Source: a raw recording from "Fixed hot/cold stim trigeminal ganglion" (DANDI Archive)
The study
Larval zebrafish with a nuclear calcium indicator in their neurons are imaged by two-photon microscopy while flowing water is warmed and cooled in a fixed sequence. The target is the trigeminal ganglion, which holds the head's somatosensory neurons; the description also names the lateral hypothalamus.

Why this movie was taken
It is one of many recordings (several planes per fish, each with its own stimulus run), collected to compare responses to hot and cold. Nobody chose it for what it shows. Fish 50, 5 days old, nac -/-; Elavl3-H2B:GCaMP6s (nuclei brighten as calcium rises); 'vglut' in the file name may mean a second label. Single plane, index 3, aimed at the trigeminal ganglion; neighbouring brain and ganglia may be in view, and no label identifies structures. 198 frames, 5.4 s averaged each, 0-1073 s; brief events are blurred. Pixels 0.434 µm. Fixed contrast; no motion or bleaching correction, so sideways or depth shifts can mimic activity. Water: 25 °C at start, 19.4 at 79 s, about 25 at 106-137 s, 30.7 at 165-177 s, 29.2 at 196 s, 33.9 at 227 s, about 32 at 252-320 s, 19.4 at 413 s, 18.4 at 498 s, about 25 at 546-627 s, 32 at 663-735 s, 25.7 at 811 s, 19.1 at 922 s, 18.5 at 971 s, 28.9 at 1024 s, 26.0 at 1053 s, 31.4 at 1073 s.

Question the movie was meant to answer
Does fluorescence of neurons in this plane change with water temperature, and if so, which cells and during which warming or cooling phases?

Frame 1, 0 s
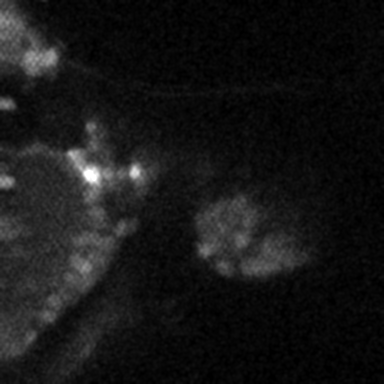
Trigeminal sensory neurons carry temperature, touch and noxious signals from the skin of the head: each has a peripheral axon ending in the epidermis and a central axon entering the hindbrain. In other work on larval zebrafish, some of these neurons respond to noxious heat. TrpV1 is an established heat receptor there, whereas losing Trpa1b abolishes responses to a chemical irritant but spares the response to heat (PMC12633415). Cooling-sensitive neurons may be present too, and hindbrain circuits reshape temperature signals before they influence swimming. Here warming and cooling of the water will test which neurons follow temperature, its direction of change, or neither. When a neuron fires, calcium entering the cell spreads into the nucleus and brightens H2B-GCaMP6s; this slow reporter, averaged over 5.4 s, shows sustained activity rather than single spikes.

At 25 °C, the neurons are at their starting level. Outside the brain, a compact, two-lobed cell cluster is dim and fairly even, with a few brighter nuclei along its margin; it is probably a cranial ganglion, possibly the trigeminal. Nuclei also line the edge of the brain beside darker, probably neuropil-rich tissue. Two intense spots near that edge could be neurons with high resting calcium, but strong indicator expression or a second label would look the same. One frame cannot separate these, so only changes over time will reveal responses.

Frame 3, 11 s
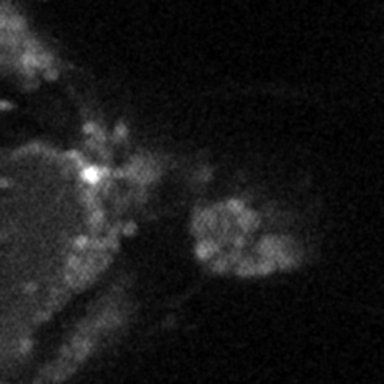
The optical plane is probably cutting through a slightly different depth of the head, so these changes cannot be read as neurons responding to temperature. Within 11 s, the ganglion's two lobes come to look more continuous along their lower margin, its nuclei become more distinct around a dimmer core, new nuclei appear beside the brain, and a band of tissue outside the brain brightens. Such simultaneous changes in outline and cell content across separate tissues fit sample or focus drift better than coordinated firing; calcium would brighten nuclei without rearranging them.

The outer of the two intense spots has mostly faded by 5 s and given way to a broad, dim patch by 11 s, so it probably left the plane, although a falling calcium signal could contribute. The inner spot stays intense, which fits strong expression, a second label or high resting calcium. The ganglion's overall brightening is equally ambiguous, leaving no secure baseline before the cooling to 19.4 °C at 79 s.

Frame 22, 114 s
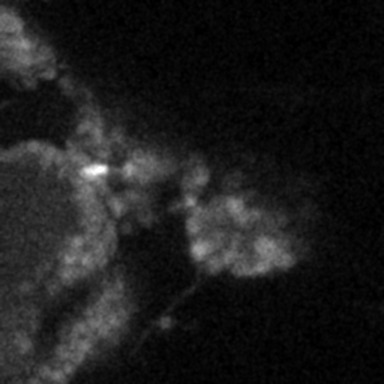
The ganglion shows no secure temperature response over this first cooling and rewarming, because the tissue sampled changes with the temperature. Around the 19.4 °C trough, at 82–98 s, the ganglion again has the dim, notched outline it had in the first seconds. By 114 s, near 25 °C, its notch has filled, cells have appeared at its inner upper corner, and the band outside the brain is brighter. A similar, weaker shift came and went at 27–44 s, so thermal movement of the sample or optics probably contributes, though not exclusively.

A better candidate is a small group of neurons at the margin of the separate upper cell mass, which begins to brighten at 54–65 s, while the ganglion's outline barely changes, peaks near 82 s at the coldest water and dims by 98 s. These cells could be cold-responsive, but one cycle cannot exclude spontaneous firing or a depth shift, especially at the peak. A cell in the tissue between the brain edge and that mass also flares at 54–76 s and is dim again by 82 s, before the water rewarms; one burst does not tie it to cooling.

A thin process from the ganglion's lower edge, clear again at 114 s, is probably a nerve branch seen through cytoplasmic indicator or a second label.

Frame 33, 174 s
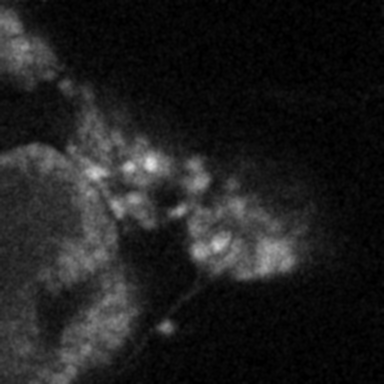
Warming now brings the first convincing candidates for heat-activated sensory neurons. As the water climbs from 25 °C to about 30.7 °C, two nuclei in the band between brain and ganglion switch on, the inner one at 158–163 s and the outer one between 163 and 174 s, so this band holds neurons, perhaps of another cranial ganglion. In the ganglion, an elongated nucleus near the inner lower edge brightens by 163 s, wavers, and is strongest at 174 s. Their neighbours change less, as expected if only some cells are heat-sensitive. Calcium entering through warmth-gated channels and during firing could explain this, though the channels are unseen.

Depth still shifts: the round body beside the nerve branch is clear at 125–136 s, faint at 153 s and strongest at 174 s. However, similar tissue at 120–136 s, near 25 °C, lacked these bright nuclei, which favours calcium. The cell at the ganglion's inner upper corner was already as bright at 125 s, so its return by 174 s is better explained by focus than by heat.

One neuron beside the brain flares at 142 s, when the water has barely left 25 °C, and is dim by 153 s, probably a brief burst with no clear link to warmth.

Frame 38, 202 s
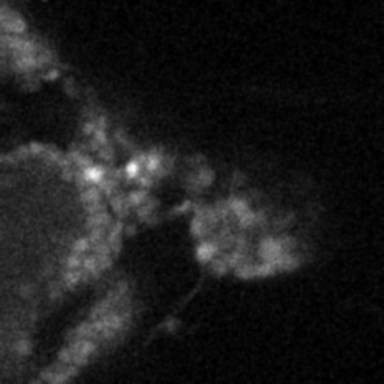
The heat-activated candidates do not behave as one group. In the ganglion, the elongated nucleus near the inner lower edge sinks into its surroundings between 174 and 180 s, while the cell beside it stays visible and the water is only just leaving its 30.7 °C plateau. By 185 s the surrounding tissue again looks as it did at 174 s, yet this nucleus stays dim, so a brief burst ending, or a neuron adapting to steady warmth, fits better than a depth excursion. The drop is nevertheless fast for a slow nuclear indicator.

As the water eases to 29.2 °C at 196 s, the two bright band neurons diverge: the outer one fades after 185 s, while the inner one remains bright and dominates by 202 s. A spot at the brain edge also brightens. The inner upper corner cell fades alongside the round body by the nerve branch, and the brain's internal borders shift by 202 s. Depth change therefore probably contributes, particularly to the corner cell and perhaps to the outer band neuron. The coming rise to 33.9 °C will test whether these neurons reactivate.

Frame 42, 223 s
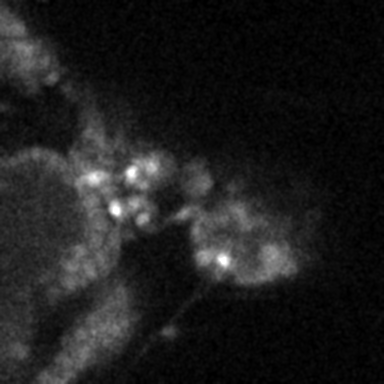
The renewed warming, from 29.2 °C toward 33.9 °C, switches on a ganglion neuron that was silent before. A compact round nucleus beside the steadier inner lower neuron goes from inconspicuous to intense between 212 and 218 s, with the water near 33 °C. It lies about 5 µm closer to the ganglion's lower edge than the elongated nucleus that was bright at 174 s, so these are probably two different heat candidates, perhaps with different thresholds. The outer band neuron regains brightness by 223 s, the inner one stays bright, and another band cell follows by 223 s. Staggered onsets could reflect different thresholds, or skin territories that warm at different rates.

A nucleus between the brain and the ganglion also brightens slightly by 212 s and strongly by 218 s. It sits where the neuron beside the brain flared at 142 s, in water near 25 °C, so it is probably the same cell and a weaker heat candidate.

Depth still drifts: the round body on the nerve branch fades at 207–212 s and then returns. But the ganglion looks much alike at 202 and 218 s, and its bright nucleus appears only at 218 s, which favours calcium. The brain-edge spot peaks around 207–212 s and then dims, so it tracks warming less clearly.

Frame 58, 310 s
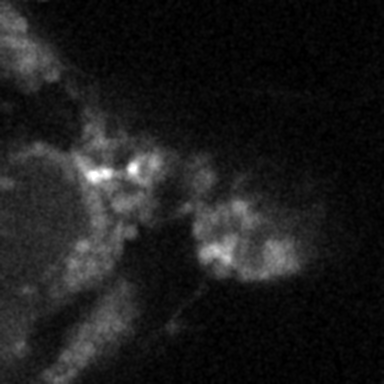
Heat-activated candidates now separate into sustained and intermittent responders. The inner band neuron stays intense and its outer partner moderately bright through the whole 32–34 °C period; both were much dimmer at a similar depth near 25 °C, at 120–136 s, so warmth is probably driving them rather than simply strong expression. The display reaches its ceiling for the inner one, so its finer changes are hidden.

The compact ganglion nucleus stays bright to 251 s, halves by 256 s and is lost among its neighbours by 261 s, although the water remains near 32 °C and the tissue around it hardly changes. It fires again at 294 s and at 310 s. Adaptation, or a threshold close to 32 °C that small unrecorded ripples can cross, could explain this. At 310 s a cell just above it lights at the same time, forming a two-part clump.

The nucleus between brain and ganglion dims by 240 s and flares again at 294 s; given its 142 s burst near 25 °C, touch or spontaneous firing could drive it as easily as warmth. The connecting strand fades by 310 s and the brain's borders change, so the plane has probably shifted slightly, but not enough to explain the clump.

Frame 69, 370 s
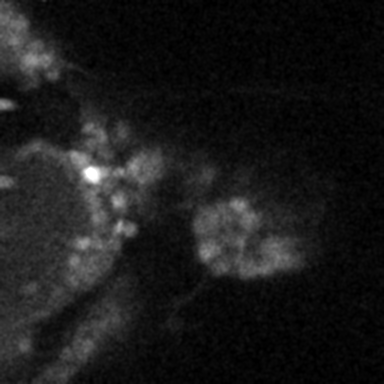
Cooling from about 32 °C toward 19.4 °C now accompanies the silencing of the sustained heat-activated neurons. The inner band neuron stays intense to 343 s, weakens by 349 s and falls stepwise until little is left by 370 s, at about 25 °C, and its outer partner fades alongside it, as expected if warmth drove their firing. The connecting strand and the round body on the nerve branch fade too, so depth drift adds to the loss, but these neurons were bright at a comparable depth while the water was warm, at 202–212 s for the inner one. Small cells at the brain edge sharpen from 349 s and are probably entering the plane rather than responding to cold.

The clump of ganglion neurons bright at 310 s is gone by 316 s, before the cooling begins. Tissue around it is little changed, which favours a brief burst over a plane shift. One neuron at the ganglion's inner lower edge stays bright longer and dims gradually. The neuron between brain and ganglion fires once more at 327 s.

Neurons at the upper cell mass margin brighten by 370 s, as during the first cooling. That repeat modestly supports cold sensitivity, though the drift may also recur with temperature.

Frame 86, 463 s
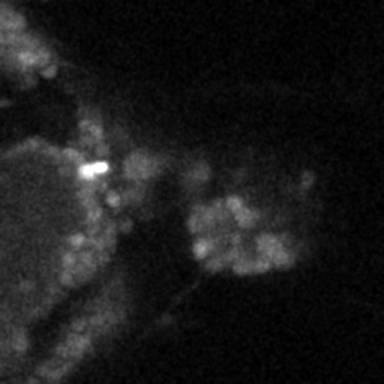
The strongest cold candidates are the neurons at the margin of the upper cell mass, which brighten with cooling and fade during steady cold. They rise clearly from about 400 s, as the water passes 21 °C, peak near 425 s just after it reaches 19.4 °C, and fall by 435–446 s although it remains cold. One of them brightens again at 452–458 s before fading by 468 s, so the decline is not smooth. Adapting cold-sensitive input or firing could produce this, and its recurrence after the first cooling strengthens the case, although the plane is also at its most displaced near 425 s, which probably exaggerates the peak. Two small cells at the brain edge are also bright through 414 s and fade by 430–447 s, so my earlier reading that they merely entered the plane may be too simple, though depth change remains possible.

Most ganglion neurons show no clear cold response. One at the inner lower edge looks brighter by 463 s, but by then the notch and nerve branch are sharper, a cell has appeared beyond the ganglion, and tissue has moved sideways. The neuron beside the intense brain-edge spot flickers, then flares at 463 s; this shift could explain that too.

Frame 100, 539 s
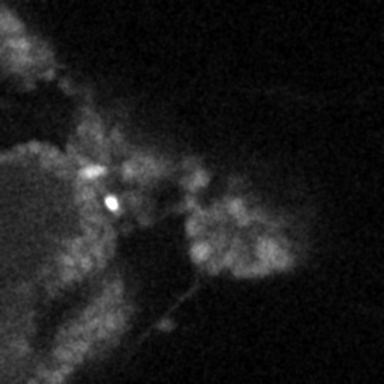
A neuron just outside the brain edge fires as the water rewarms from 18.4 °C at 498 s toward 25 °C. It is barely visible at 512 s, brightens by 523 s with the water still near 22 °C, and flares strongly by 539 s. The ganglion looks much alike at 512 and 528 s, so at least the onset is probably calcium. But it occupies the same place, relative to brain edge and ganglion, as the neuron that flared at 142 s near 25 °C and at 218 and 294 s in warm water. It is probably one cell that fires at many temperatures, so rewarming may be only a coincidence. A nucleus at the brain-facing end of the band also brightens at 528–534 s, near 23–24 °C, then weakens; its position matches the inner heat-activated band neuron, which can apparently fire briefly below its warm range.

By 539 s the ganglion's notch has filled and its inner upper corner cells and nerve-branch body have returned, as after the first cold trough. That repeat strengthens the case for temperature-linked depth drift, which may exaggerate the flare.

The cell beside the intense brain-edge spot decays between 474 and 501 s in a stable ganglion plane, making its 463 s flare look more like a cold-phase or spontaneous burst than I allowed. The ganglion's inner lower neuron stays bright throughout, without a clear rewarming response.

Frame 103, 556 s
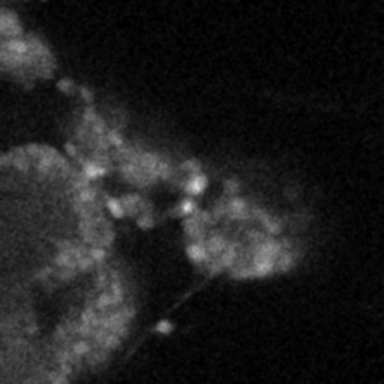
The neuron just outside the brain edge falls silent, or leaves the plane, as the water levels off near 25 °C. It is still intense at 545 s, drops sharply by 550 s and is only modestly bright by 556 s. A burst would end this way, with nuclear calcium clearing over several seconds. But the brain-edge spot that stayed bright through earlier plateaus dims too after 545 s, and small neighbours appear beside the flaring cell, so depth drift probably steepens the fall.

Two cells at the ganglion's inner upper corner brighten strongly by 550–556 s, the lower becoming a compact bright spot. The nerve-branch body brightens with them, while the ganglion's core darkens and the brain's internal gap changes shape. This joint return repeats the earlier rewarming pattern and favours tissue moving into focus, though the lower corner cell's sharp rise could include calcium. The ganglion's inner lower neuron changes little, still showing no clear rewarming response.

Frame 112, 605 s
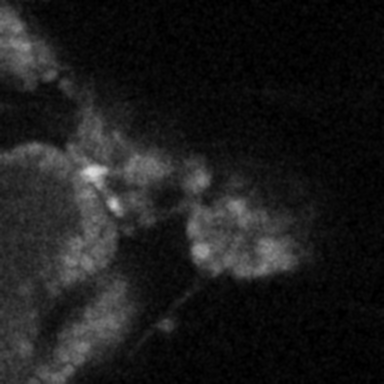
The neuron just outside the brain edge fires again, although the water is holding near 25 °C, so rising temperature is not needed to drive it. It dims to 588 s, then flares at 594–599 s together with the cell beside the intense brain-edge spot; both have faded by 605 s. Nearby brain and ganglion look much alike at 588 and 599 s, which favours calcium. Shared input, touch or spontaneous activity could drive both, though each has also flared alone. A thin strand between them, already visible at 577 s, hints at a connecting process, but shows no synapse.

The ganglion's lower corner cell loses its bright spot by 566 s while the upper corner cell and nerve-branch body stay bright, so its 550–556 s rise now looks more like a brief calcium burst than tissue coming into focus. Those two fade only by 588 s as the brain's gap opens, so the plane drifts even at steady temperature, perhaps as a delayed thermal effect. Most ganglion neurons show no clear response.

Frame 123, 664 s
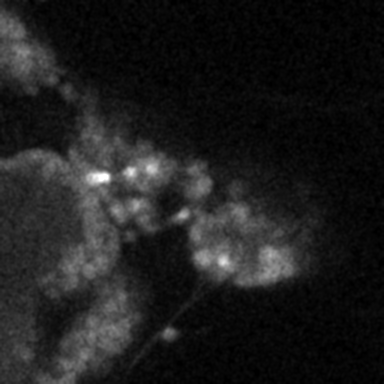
Warming from about 25 °C to 32 °C again activates a sparse group of neurons, in positions matching the earlier heat-activated candidates. The inner band neuron brightens by 648 s, near 29 °C, and its outer neighbour by 659–664 s; by 664 s, with the water at 32 °C, the compact ganglion nucleus beside the steadier inner lower neuron is also bright. Most of the ganglion changes far less, so heat-gated input probably drives only a subset, with the inner band neuron having the lower threshold, as in the first warming.

This recurrence strengthens the case for heat sensitivity, but a nucleus on the strand brightens together with the nerve-branch body, faint at 643 s and sharp again at 664 s, so temperature-linked drift recurs too. Similar tissue at 125–136 s lacked the bright band and ganglion nuclei, which favours calcium for those.

The neuron just outside the brain edge fades by 615 s, brightens at 632–637 s before most of the warming, and again at 659 s, dimming by 664 s. Having fired in cold, rewarming and steady water, it is not a clear heat responder.

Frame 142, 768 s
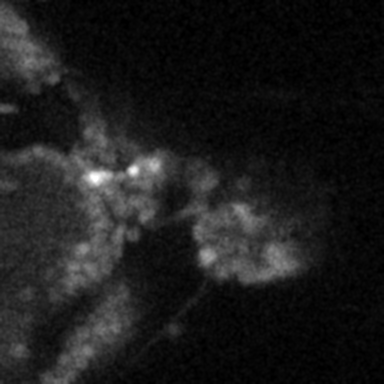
The heat-activated neurons respond to the 32 °C plateau in different ways. The inner band neuron stays bright throughout and into cooling, as does its outer partner, which is weaker by 768 s. Both were much dimmer at a similar depth near 25 °C, so this is probably sustained activity under warmth rather than a simply bright cell.

The compact ganglion nucleus beside the steadier inner lower neuron instead switches on and off: it is lost by 681 s, intense again by 708 s, dips at 719 s, is intense once more to about 746 s, and is gone by 757 s as the water falls just below 31 °C. The tissue around it barely changes at these switches, so recurrent bursting near a threshold, or adaptation and recovery, fits better than depth shifts.

The neuron just outside the brain edge fires at 692 s and again at 724 s, on a schedule of its own. The nucleus on the strand dims from about 697 s and is lost into the strand by 768 s; the nerve-branch body and corner cells fade too, so focus may account for much of this. Their fading again accompanies cooling and probably reflects drift.

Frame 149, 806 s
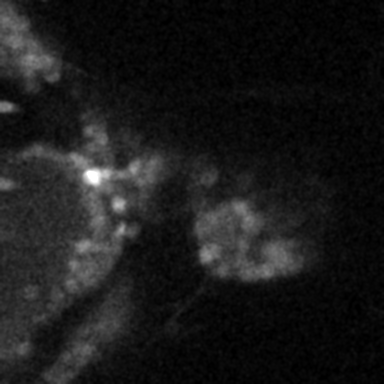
Cooling, from about 32 °C at 735 s to 25.7 °C at 811 s, now coincides with falling signal in the heat-activated band neurons. The inner one dims stepwise to 806 s and its outer partner blends into its surroundings, as expected if warmth-driven input were lost. But the strand to the ganglion and nearby band tissue fade too, and the ganglion's notch reopens, so the recurring depth drift shares the credit.

Two faster events are more likely calcium. The neuron beside the intense brain-edge spot flares at 784 s and is dim by 795 s, while its neighbours barely change. It flared before in steady cold, at 463 s; firing now in much warmer water makes it look spontaneous or driven by some other input rather than cold-tuned. Then the neuron just outside the brain edge, indistinct at 801 s, switches on by 806 s in nearly unchanged tissue. It has already fired in warm, rewarming and steady water, so cooling is unlikely to be its specific trigger. The ganglion's inner lower neuron softens slightly, and most of its neighbours show no clear response.

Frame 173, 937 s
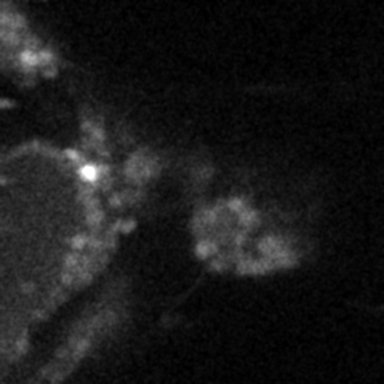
Ganglion neurons still give no clear cold response as the water falls from 25.7 °C at 811 s to 19.1 °C at 922 s, and the inner lower neuron stays bright. Outside the ganglion, neurons fire on separate schedules, which one shared cold signal would not explain. The neuron just outside the brain edge rises and falls, peaking at 850–855 and 888 s before dimming by 915 s, probably in repeated bursts. A cell at the brain-facing end of the band flares at 844 s, is gone by 871 s and flickers again at 888 s; if it is the inner heat candidate, it is not purely heat-driven. The cell beside the intense brain-edge spot is bright at 893–915 s and lost by 937 s, leaving its tuning unresolved.

Two neurons at the upper cell mass margin brighten between 910 and 937 s, a third association with cooling. They rise clearly once the water passes about 20–21 °C, much as they did at 400 s and close to the 21–22 °C of the first cooling, which suggests a threshold rather than a response to the start of cooling. At 850–900 s, with the plane only slightly less displaced and the water still at 21–25 °C, they were dimmer, which favours calcium, but a sharper ganglion notch at 937 s means depth drift could contribute.

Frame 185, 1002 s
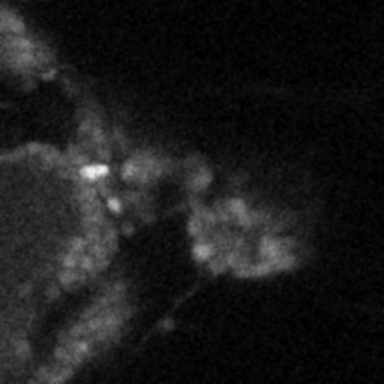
Two neurons near the brain edge fire while the water is still near its coldest, about 18.5 °C at 971 s. The cell beside the intense brain-edge spot flares by 953 s and eases only from 970–975 s; at 970 s the neuron just outside the brain edge switches on strongly. The ganglion looks similar across these onsets, and the second neuron then fades gradually to 1002 s, as expected for slow clearance of nuclear calcium after a burst. This onset precedes most of the warming toward 28.9 °C, so with its bursts in warm and steady water the neuron shows no temperature preference; recurrent spontaneous firing or non-thermal input fits best.

The upper-mass margin neurons stay fairly bright, with fluctuations, to about 985 s and are much weaker by 1002 s. Lost cold drive could explain this, but the ganglion's corner cell, connecting strand and nerve-branch body return together at 1002 s, repeating the depth drift seen with earlier warming. The ganglion's inner lower neuron stays bright, with no clear temperature response.

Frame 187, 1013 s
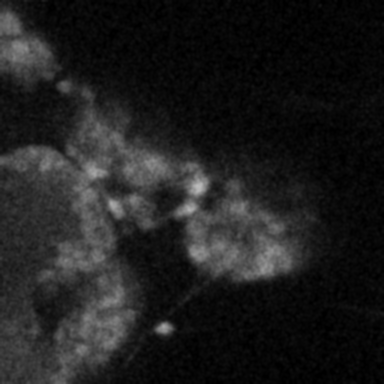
The optical plane is shifting through the head as the water rewarms toward 28.9 °C, so the largest changes are probably cells entering or leaving focus. The intense brain-edge spot loses most of its brightness by 1008 s and more by 1013 s. Meanwhile the ganglion's upper corner cell and the nerve-branch body brighten, the lower corner cell emerges as a compact spot, and the brain's internal gap closes toward the ganglion. A shared calcium signal would not reshape tissue borders.

The same combination accompanied the 539–556 s rewarming. The lower corner cell may still add calcium on top of focus: it is brighter now than it was at 561–566 s, when the plane had reached a similar depth after its earlier spot had faded. Warmth or an independent burst could be responsible, and this single plane cannot say which.

The neuron just outside the brain edge stays moderately bright, and the ganglion's inner lower neuron softens slightly. Most ganglion neurons show no clear warming response.

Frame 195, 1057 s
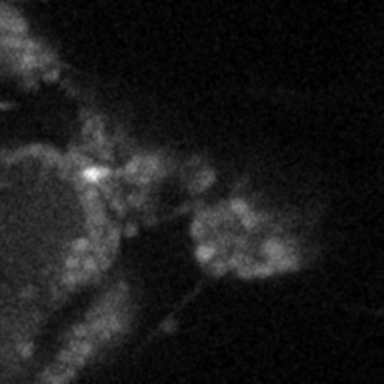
The plane sampled through the head moves out and back with the brief warming to about 28.9 °C at 1024 s and the cooling to 26.0 °C by 1053 s. The intense brain-edge spot is gone from 1019 to 1040 s, with a dark gap beside the brain near its place, then reappears at 1051 s and is intense by 1057 s. Over that return, the nerve-branch body, lower corner cell and neuron just outside the brain edge fade, and the brain's internal gap reopens. This reversible exchange makes the spot more likely a strongly labelled or tonically bright cell than a temperature responder.

The ganglion's upper corner cell may add real calcium: it jumps by 1019 s and stays intense to 1040 s while its lower partner dims slightly, so warmth could be driving it. But the plane has moved further than at any earlier time, leaving no equal depth for comparison; the cell was no brighter than expected from focus in earlier warm periods, and its fall by 1051–1057 s coincides with the plane's return. Most ganglion neurons show no clear response.

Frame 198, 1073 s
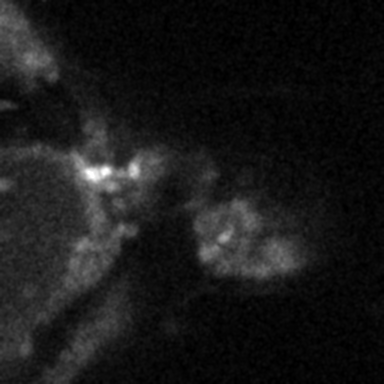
Warming from 26.0 °C toward 31.4 °C again switches on sparse neurons. An elongated ganglion nucleus, well inside the steadier inner lower neuron, flares between 1062 and 1068 s and dims by 1073 s. It is not the compact nucleus that fired at 223, 664 and 735 s, which lies about 9 µm nearer the lower edge; in shape and place it is closer to the elongated nucleus of 174 s, perhaps the same cell at a different depth. The neuron at the brain-facing end of the band begins brightening at 1068 s and is intense by 1073 s. Most ganglion neurons do not join them. Heat-gated input to a subset would explain this.

The plane still moves, but the nerve-branch body and connecting strand now fade and the ganglion's notch deepens, the reverse of earlier warmings. Heat responses appearing despite this opposite drift make calcium the likelier cause, though cells could still be entering focus.

The cell beside the intense brain-edge spot also fires by 1073 s; having flared in cold too, it remains untuned to temperature as far as this movie shows. Overall, a few neurons probably respond to warming: the band pair in a sustained way, a ganglion nucleus near 32 °C in bursts. Cold responses are most plausible at the upper cell mass margin, and no ganglion cell shows one securely.

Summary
Trigeminal neurons carry temperature and touch from the head skin to the hindbrain, and nuclear GCaMP6s reports their sustained firing. Most neurons in the two-lobed cell group, probably the trigeminal ganglion, showed no clear temperature response. Two neurons in the band between brain and ganglion brightened in all three large warm steps up to 33.9 °C: the inner one at 158–163 s, the outer at 163–174 s, both again by 223 s after the outer had dipped, and both again at 648–664 s. They stayed bright through both long warm periods and faded on cooling. A compact ganglion nucleus fired in bursts at 218–251, 294, 310, 664–670 and 708–746 s, only with the water near or above 32 °C. A separate elongated ganglion nucleus fired at 163–174 s; a similar one, perhaps the same cell, fired at 1068 s.

Neurons at the upper cell mass margin brightened in all three cold periods, as the water passed about 20–22 °C. A neuron just outside the brain edge fired at least ten times between 18.5 and 34 °C, without temperature preference; its bursts at 218 and 294 s are easily mistaken for heat responses. The sampled plane shifted repeatedly, usually with temperature and with a lag.

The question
Yes, for a few cells. The best warming responder is the inner band neuron: it was bright in every 5.4 s sample at or above 30 °C and in none below 22 °C, and nearly twice as bright as in samples near 25 °C taken at a similar depth. Its outer partner behaved similarly, though it was less bright and more sensitive to drift. The inner one is not purely a heat cell, since it also fired briefly at 528–534, 844 and 888 s in cooler water. The compact ganglion nucleus was on in every sample above 32.5 °C, about half of those between 31.5 and 32.5 °C, and none below 30 °C; the tissue around it barely changed when it switched off or back on within the warm plateaus.

Cold responses at the upper mass margin are probable but smaller: about 17% brighter in cold than near 25 °C at similar depth. The plane's displacement adds to their peaks, and they were also bright at 0 s, when the plane was most displaced. No ganglion neuron shows a secure cold response. These comparisons match depth along one axis only, the display clips the brightest cells, and this is one plane in one fish, so volumetric, motion-corrected repeats are needed.

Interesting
1. The compact ganglion nucleus switched on and off several times while the water stayed near 32 °C. It may sit close to a threshold that small ripples cross, or adapt, recover and burst again. I am confident of the switching, not of the cause. Slow ramps and long holds around 31–33 °C with faster imaging, with and without TrpV1 loss, would test this.

2. Two neurons near the brain edge burst repeatedly at all temperatures, sometimes together (594–599 s) and sometimes apart. They could be spontaneously active or serve another sense. I am fairly confident of the activity, but not of any link between the cells. Recording without stimuli, then with touch or flow, would help; paired recording could test connection.

3. The most consistent heat responders lie in the band, not in the ganglion the recording aimed at. The band is joined to the ganglion by a strand and may be another cranial ganglion, a further part of the trigeminal, or cells along a nerve root. The anatomy is visible; its identity is a guess. Tracing axons and labelling sensory neurons and glia in a z-stack would resolve it.

